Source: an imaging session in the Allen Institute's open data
# Seven VIP interneurons in visual cortex, and the two pictures that let them fire

Seven inhibitory neurons in one patch of a mouse's primary visual cortex largely agreed about eight photographs. Each flash of a photograph interrupted their activity, but two of the eight interrupted it less completely than the others. While either of those two was being repeated, the cells were two to three times as active. The difference outlasted the picture: when a flash was skipped and the screen stayed grey, the cells' activity climbed about twice as far if the last picture had been one of those two.

These are VIP interneurons, best known for signalling running and arousal, and their response to a missing stimulus has been described as a general surprise signal. In this session they look more like cells under a visual brake. The animal's state pushes them up, pictures hold them down, and the firmness of the hold depends on the picture.

## The circuit and the experiment

VIP cells, named for the vasoactive intestinal peptide they make, mainly inhibit other inhibitory neurons. Their chief targets are somatostatin cells, which inhibit the dendrites of excitatory pyramidal cells. Active VIP cells can therefore free pyramidal cells to respond more strongly. Somatostatin cells inhibit VIP cells in return, and the two have opposite tastes: strong, high-contrast patterns excite somatostatin cells and suppress many VIP cells (Millman and colleagues, eLife, 2020). VIP cells also receive excitation from the acetylcholine system of the basal forebrain, one route by which running and arousal reach the cortex. All of this comes from other work. Only VIP cells were observed here.

The cells lay 175 micrometres deep, in layer 2/3 of a 134-day-old female mouse. They carried the calcium indicator GCaMP6f and were imaged 31 times a second. Activity is the percentage by which fluorescence exceeded its resting level, background included, and changes are in percentage points. Unless a cell is named, numbers are averages of the seven.

For an hour, a natural picture flashed for a quarter of a second every three quarters of a second, with grey in between. The mouse earned water by licking when the picture changed. On 155 occasions a flash was omitted. Five minutes of plain grey came before and after the task, and then ten showings of a 30-second film.

The mouse had been trained on other pictures and was meeting this set for the third session. She caught 71 of 106 changes, but she also began licking at about one ordinary repeat in five. Premature licks postpone the next change, so each picture stayed for a long series of flashes, typically 25 seconds and sometimes nearly two minutes.

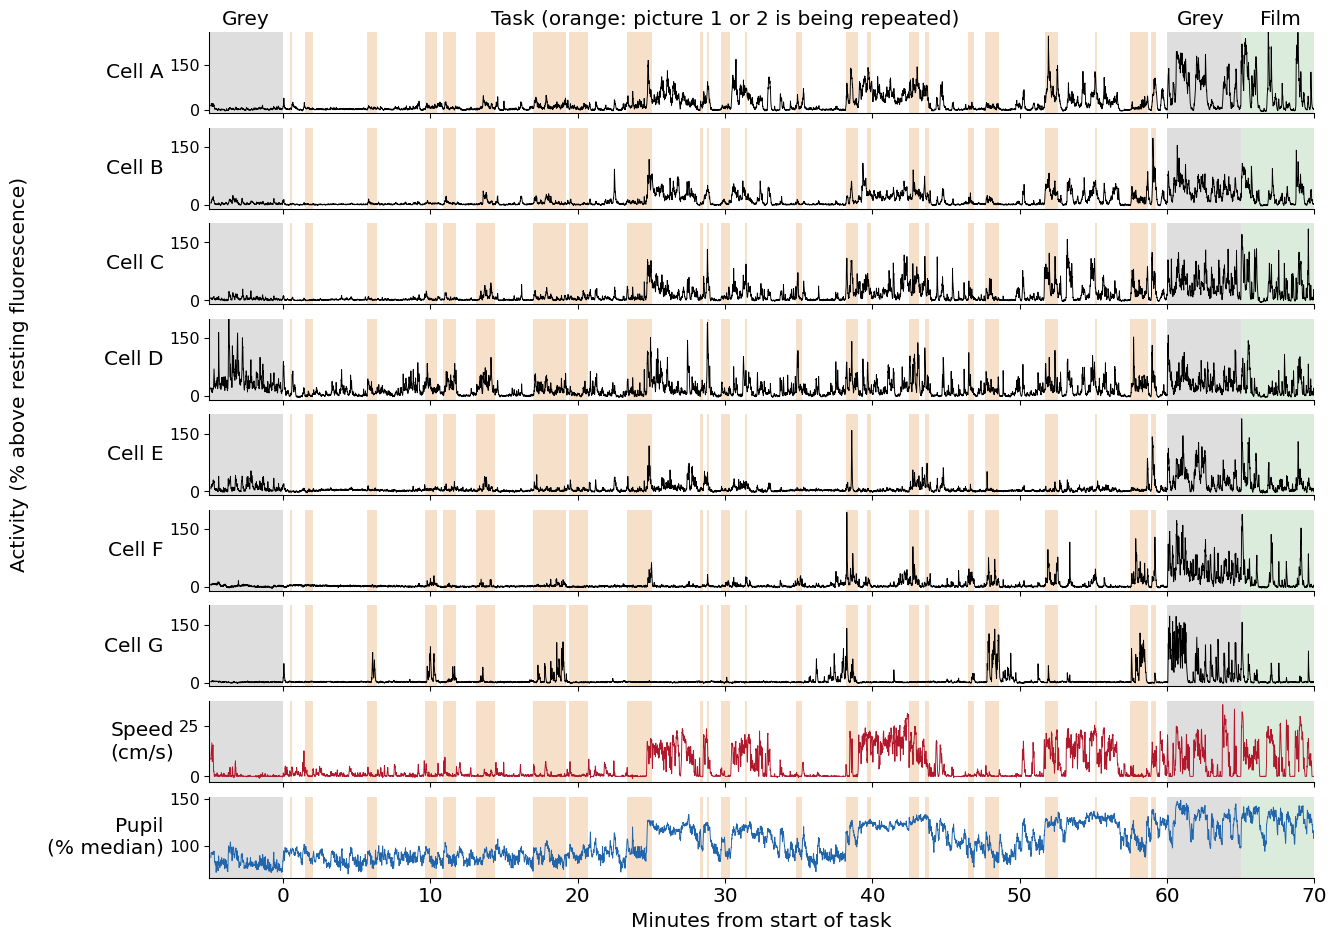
The whole session is shown above. The cells are lettered A to G by how much running raised their activity, and the pictures are numbered by how active the cells were during them. The mouse hardly ran for the first 25 minutes of the task and afterwards alternated between running and standing. The densest activity came after the task, on the grey screen.

## By the third session, these pictures already interrupt the cells

Pictures that are new to a mouse typically excite VIP cells. Familiar ones suppress them, and the cells instead ramp up in the gaps between flashes (Garrett and colleagues, eLife, 2020). After only two earlier sessions with this set, these cells showed the familiar pattern.

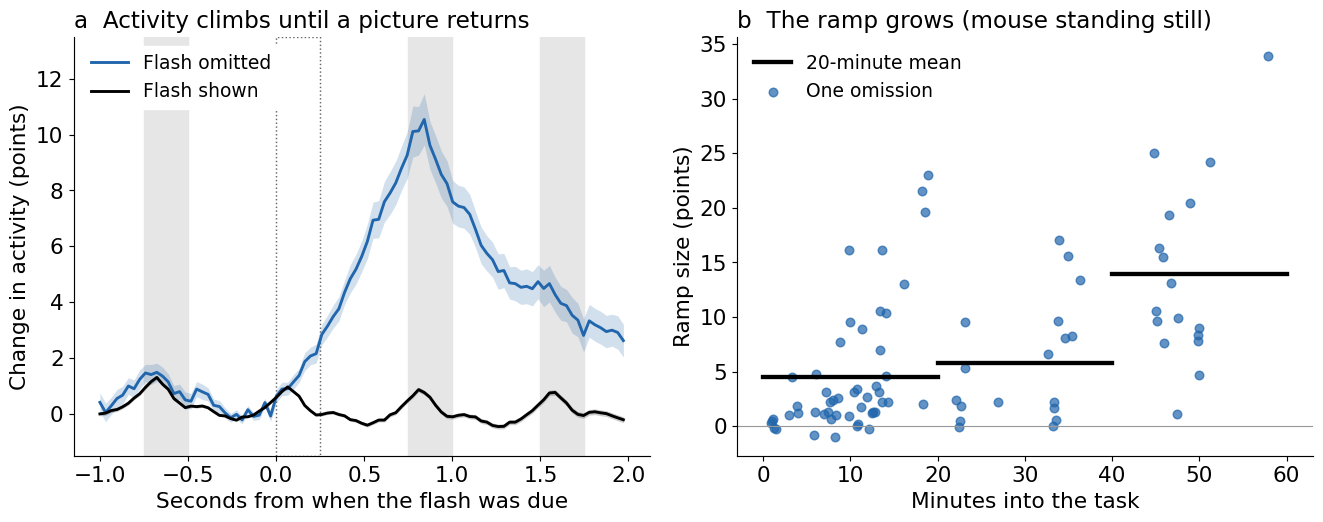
In the left panel, grey bars mark flashes and the dotted box marks the flash that was either shown or omitted. In the ordinary rhythm, activity rose late in each gap, peaked 30 to 100 milliseconds after the picture appeared, and then fell in all seven cells. Firing, as inferred from the calcium signal, dropped during the flash to 46% of its level just before.

When a flash was omitted, the rise simply continued. It departed from the ordinary course about 130 milliseconds after the flash was due, when the fall would normally have been under way. It ended within about 120 milliseconds of the next picture's arrival. This ramp averaged 8 points and was present in every cell, ranging from 3 to 17 points (each p < 0.001 against ordinary flashes). It was as large on the 86 omissions without licking. Neither running speed nor sideways brain movement changed with it, and the pupil widened by under 2%.

The simplest mechanism is release from inhibition. Each picture probably recruits somatostatin cells, which suppress VIP cells, and the VIP cells recover until the next picture arrives. Nothing in that account requires the cortex to notice an absence. Electrical recordings in the same task also found that firing in visual cortex ramps straight through the moment of omission (Nitzan and Buzsáki, Science Advances, 2025).

## Every cell's favourite is one of the same two pictures

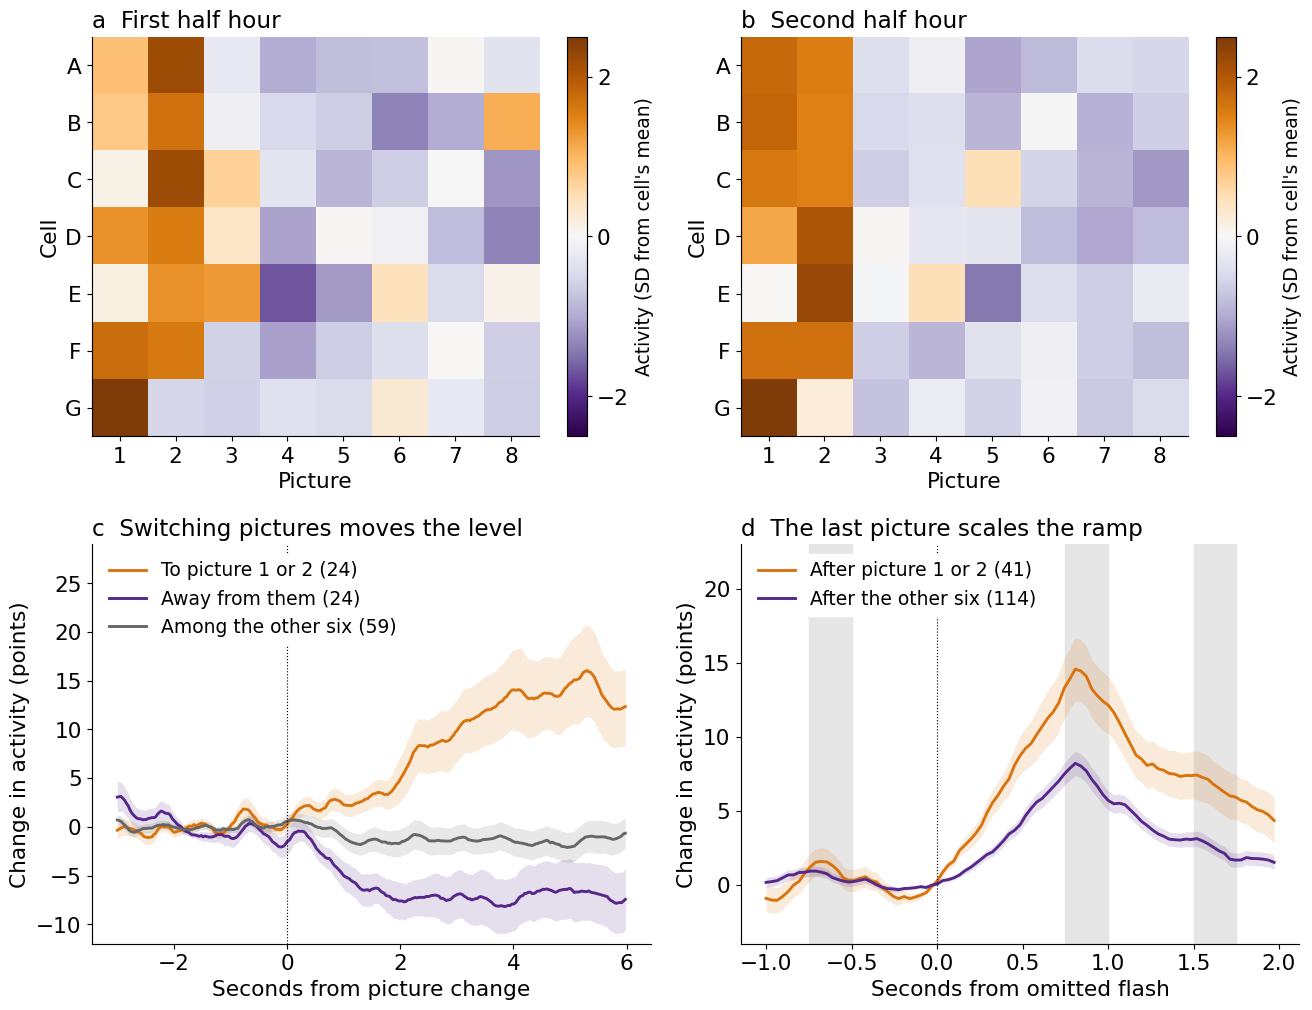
The upper panels show each cell's activity during each picture, after allowing for running, pupil size, licking and time. In both halves of the task, every cell's best picture was picture 1 or picture 2. Five cells favoured both, while cell G clearly favoured only picture 1 and cell E only picture 2.

With the mouse standing still, activity averaged 10.6% during these two pictures and 3.6% during the other six, at virtually the same pupil size. With the mouse running, it averaged 37% and 18%, at the same speed. The pair already led in the first half hour, and in the second it gave 17% against 4% in the still mouse. In every cell, the picture mattered beyond what behaviour, gaze and brain movement could predict (p ≤ 0.02).

The cells' profiles across the eight pictures correlated with one another at a median of 0.76, and each cell's profile correlated between the two halves at a median of 0.86. Both similarities rested on the favoured pair: among the other six pictures, they fell to about 0.1 or less. Four cells also swapped their first choice between pictures 1 and 2.

The level moved when the picture did (panel c). After a switch to the favoured pair, activity built up from 10% to 24% at three to six seconds, rising on 21 of 24 occasions. After a switch away, it fell from 19% to 12% within three seconds. Switches among the other six pictures had no reliable effect. The slowness of the calcium signal accounts for some of these delays.

Favoured does not seem to mean that the flash excited the cells. Inferred firing still dipped during pictures 1 and 2, to 65% of its level just before the flash, whereas the other six cut it to 26%. A reasonable guess is that these two pictures place little contrast in the part of the visual field that this patch of cortex serves. They would then recruit the local somatostatin cells weakly, sparing neighbouring VIP cells together. The pictures were not available to check this, and brightness may also matter. Judged by stray light from the screen, picture 2 was the darkest, and darker pictures tended to allow more activity (a correlation of 0.70, p = 0.05).

A weak brake is probably not the whole story for cell G. Late in the session, with the mouse still, it was about twice as active during picture 1 as on plain grey, which suggests that this picture also adds drive.

## The response to a missing picture depends on the last one seen

During an omission the screen is the same grey whatever came before. Yet the ramp averaged 12.1 points after the favoured pair and 6.7 points after the other six (panel d above). Allowing for running, pupil size and time in the session left the contrast intact, at 13.0 against 6.4. Picture 2 contributed most, with about 17 points against 11 for picture 1.

The preceding picture mattered for the group (p < 0.001) and for four of the seven cells individually. It still mattered for the group, and for three cells, after allowing for how active each cell was just before the omission. Cell D, which had the largest ramp, produced it after every picture with no reliable difference among them.

This departs from a report based on many sessions with familiar pictures, which describes the VIP omission response as carrying no information about the preceding picture (Najafi, Russo and Lecoq, iScience, 2025). The difference might reflect the newer pictures, or one patch of cortex that happened to view very unequal parts of them.

It need not mean that the cells predict a particular picture. The two pictures that allowed the most ongoing activity were followed by the largest ramps. Lingering suppression would produce that, since cells that have been pushed down less can recover sooner. Because the last picture was also the expected one, this experiment cannot separate an after-effect from an expectation. The after-effect is the more economical reading.

## The ramp triples over the hour

Counting only omissions when the mouse stood still, the ramp averaged 4.5 points in the first 20 minutes, 5.8 in the next 20 and 13.9 in the last 20 (right panel of the second figure). Across these 85 omissions, its rank correlation with time was 0.60. Five cells showed a clear increase. Ongoing activity during the favoured pair also grew, from 8% to 18%, whereas the other six pictures held it near 3% early and late. The growth therefore showed where the brake was presumably weak or absent.

Arousal is an obvious rival, because the pupil was wider late in the session. But time remained a strong predictor when pupil size, speed and picture were considered together.

A drifting focus is another rival, since the cells' resting brightness changed by anything from a one-third fall to a threefold rise. However, the ramp also tripled when measured against each cell's own changing brightness. It more than doubled in cell D, which grew dimmer. It grew about fivefold in the diffuse glow between the cell bodies, which comes largely from VIP branches and should depend less on the exact focus.

The cause is unknown. The circuit may have been continuing its shift from the novel to the familiar pattern. Alternatively, a slow change in neuromodulation, as the mouse drank and became restless, may have raised the drive on VIP cells in a way that the pupil does not fully report. One session cannot separate learning from the passage of time.

## During the task, running lifts five cells and silences one

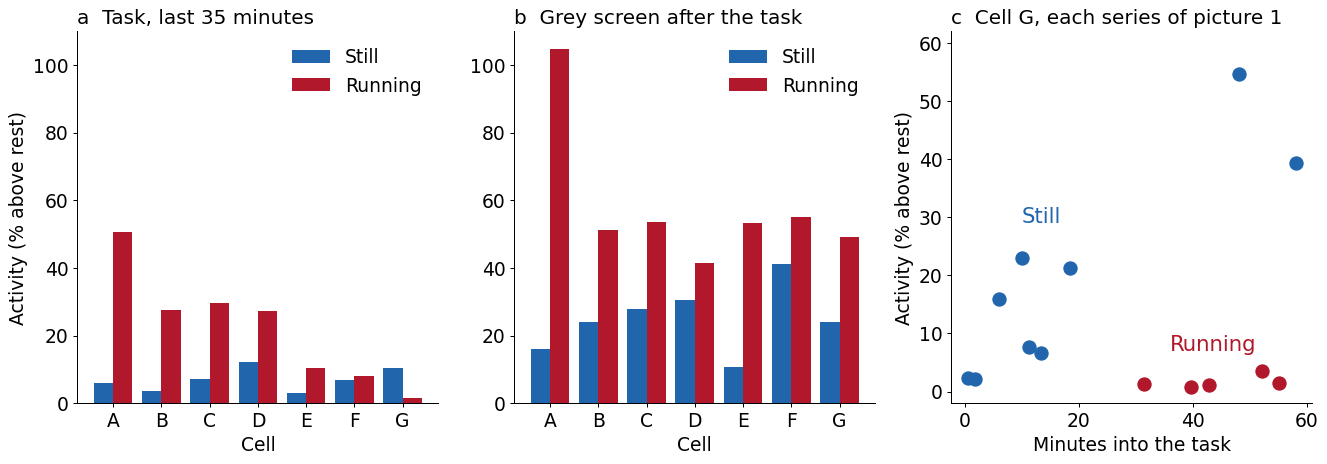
The cells agreed about pictures much more than about running. In the last 35 minutes of the task, running raised cell A from 6% to 51%. It raised cells B to E by 8 to 24 points, left cell F unchanged, and lowered cell G from 10% to 2%. Each of the six changes was beyond chance.

Running and pupil size together predicted 40 to 55% of the flash-to-flash variation in cells A, B and C, but only about 10% or less in the other four. The increase was also slow. At the start of 14 running bouts, the five excited cells took 1.3 to 3.9 seconds to get halfway to their peak, while speed took 0.3 seconds. That fits a gradual modulatory drive such as acetylcholine, though accumulating calcium contributes to the lag. Running and pupil dilation were too closely linked to assign the effect cleanly to either.

Cell G is the surprise. Picture 1 brought it to an average of 19% over nine series when the mouse was still, although it was silent in the first two. In all five series when she ran, it stayed below 4% (panel c). It had not lost responsiveness, because its two strongest series came late, with the mouse standing.

Some VIP subtypes are known to be less active during running (Bugeon and colleagues, Nature, 2022), but that does not describe this cell well. On the grey screen after the task, it averaged 49% during running and 24% at rest. That increase was uncertain (p = 0.07), but the cell could clearly fire hard while the mouse ran, which also argues against running having moved it out of focus.

Running is known to strengthen somatostatin cells' responses to large stimuli (Dipoppa and colleagues, Neuron, 2018). It could therefore increase both the drive on a VIP cell and the visual brake, with the drive winning in cell A and the brake in cell G. A plainer possibility fits equally well. During picture 1, the eye's positions in running and at rest barely overlapped, so cell G may simply have viewed a different part of its favourite picture.

## A blank screen releases more activity than the task

When the flashes stopped for good, activity rose from 5% to 96% within six seconds, as if the omission ramp had run on, although the mouse also ran briefly. Over the five minutes of grey it averaged 44%, three times the 15% of the task's last 20 minutes. The difference held when the mouse was still (25% against 8%) and when she ran (58% against 22%).

The film opened with the largest burst of the session, about 140%, as the mouse broke into a run. Overall, though, it lowered activity, to 35% when she ran and 4% when she stood, with a pupil about as wide as on grey. The high activity on grey was therefore more than a steady upward drift. After allowing for running and pupil size, six of the seven cells repeated their time course across showings, with correlations of 0.30 to 0.66. Cell B did not.

A blank screen alone was not enough, however. On the identical grey before the task, when the mouse was nearly motionless and her pupil a third narrower, activity averaged only 10%. Cell D supplied most of it, at 42%, and five cells stayed below 5%. Removing the brake seems to reveal whatever drive is present, and early in the session most cells had little. This may be the same slow change that enlarged the omission ramp.

The cells tended to rise and fall together throughout. The average correlation between pairs was 0.22 on the opening grey, 0.37 in the task and 0.47 on the closing grey, where running and pupil size accounted for the further increase. The task's pattern of strongly and weakly linked pairs resembled that on the opening grey (a correlation of 0.73, p = 0.004), but not reliably that on the closing grey (0.29, p = 0.15).

## A change barely registers, but a reward quiets the cells in a running mouse

The first flash of a changed picture, the event the mouse was working to detect, added only 0.6 points on average, with a standard error of 0.5.

Rewards rapidly activate many VIP cells across the cortex in mice learning an auditory task, with slower responses in visual cortex (Szadai and colleagues, eLife, 2022). Here, what followed a rewarded change depended on what the mouse had been doing. If she had been still, activity rose by 5.7 points three to six seconds later. Her widening pupil, her movement and the new picture were enough to account for that.

If she had been running, as on 19 occasions, activity fell by 8.4 points, about a third, within about two seconds. She slowed to drink, but similar slowdowns without water brought no fall. Nor did missed changes, and her pupil did not narrow. Something about winning or drinking the water seems to interrupt the drive that accompanies running, by a route this session cannot identify.

More VIP activity did not mean better performance. The cells were twice as active before missed changes as before detected ones, but that association vanished once pupil size and running were taken into account. The mouse licked at the flash after an omission twice as often as at an ordinary one, yet the ramp was the same size whether or not she went on to lick (8.1 against 7.9 points).

## What this patch of cortex suggests

These are seven cells in one mouse, and they are probably among the more active VIP cells in the field of view. They show that neighbouring VIP cells can share a strong, stable preference for a few natural pictures, that this preference can carry into a blank interval, and that running can affect the same cells in opposite directions.

The proposed explanation is a shared, picture-dependent brake acting against a drive that varies between cells and with the animal's state. If it is right, VIP cells free the local pyramidal cells most when the animal is alert and the local visual input is weak. It also makes a direct prediction: somatostatin cells in this same patch should respond least to pictures 1 and 2.

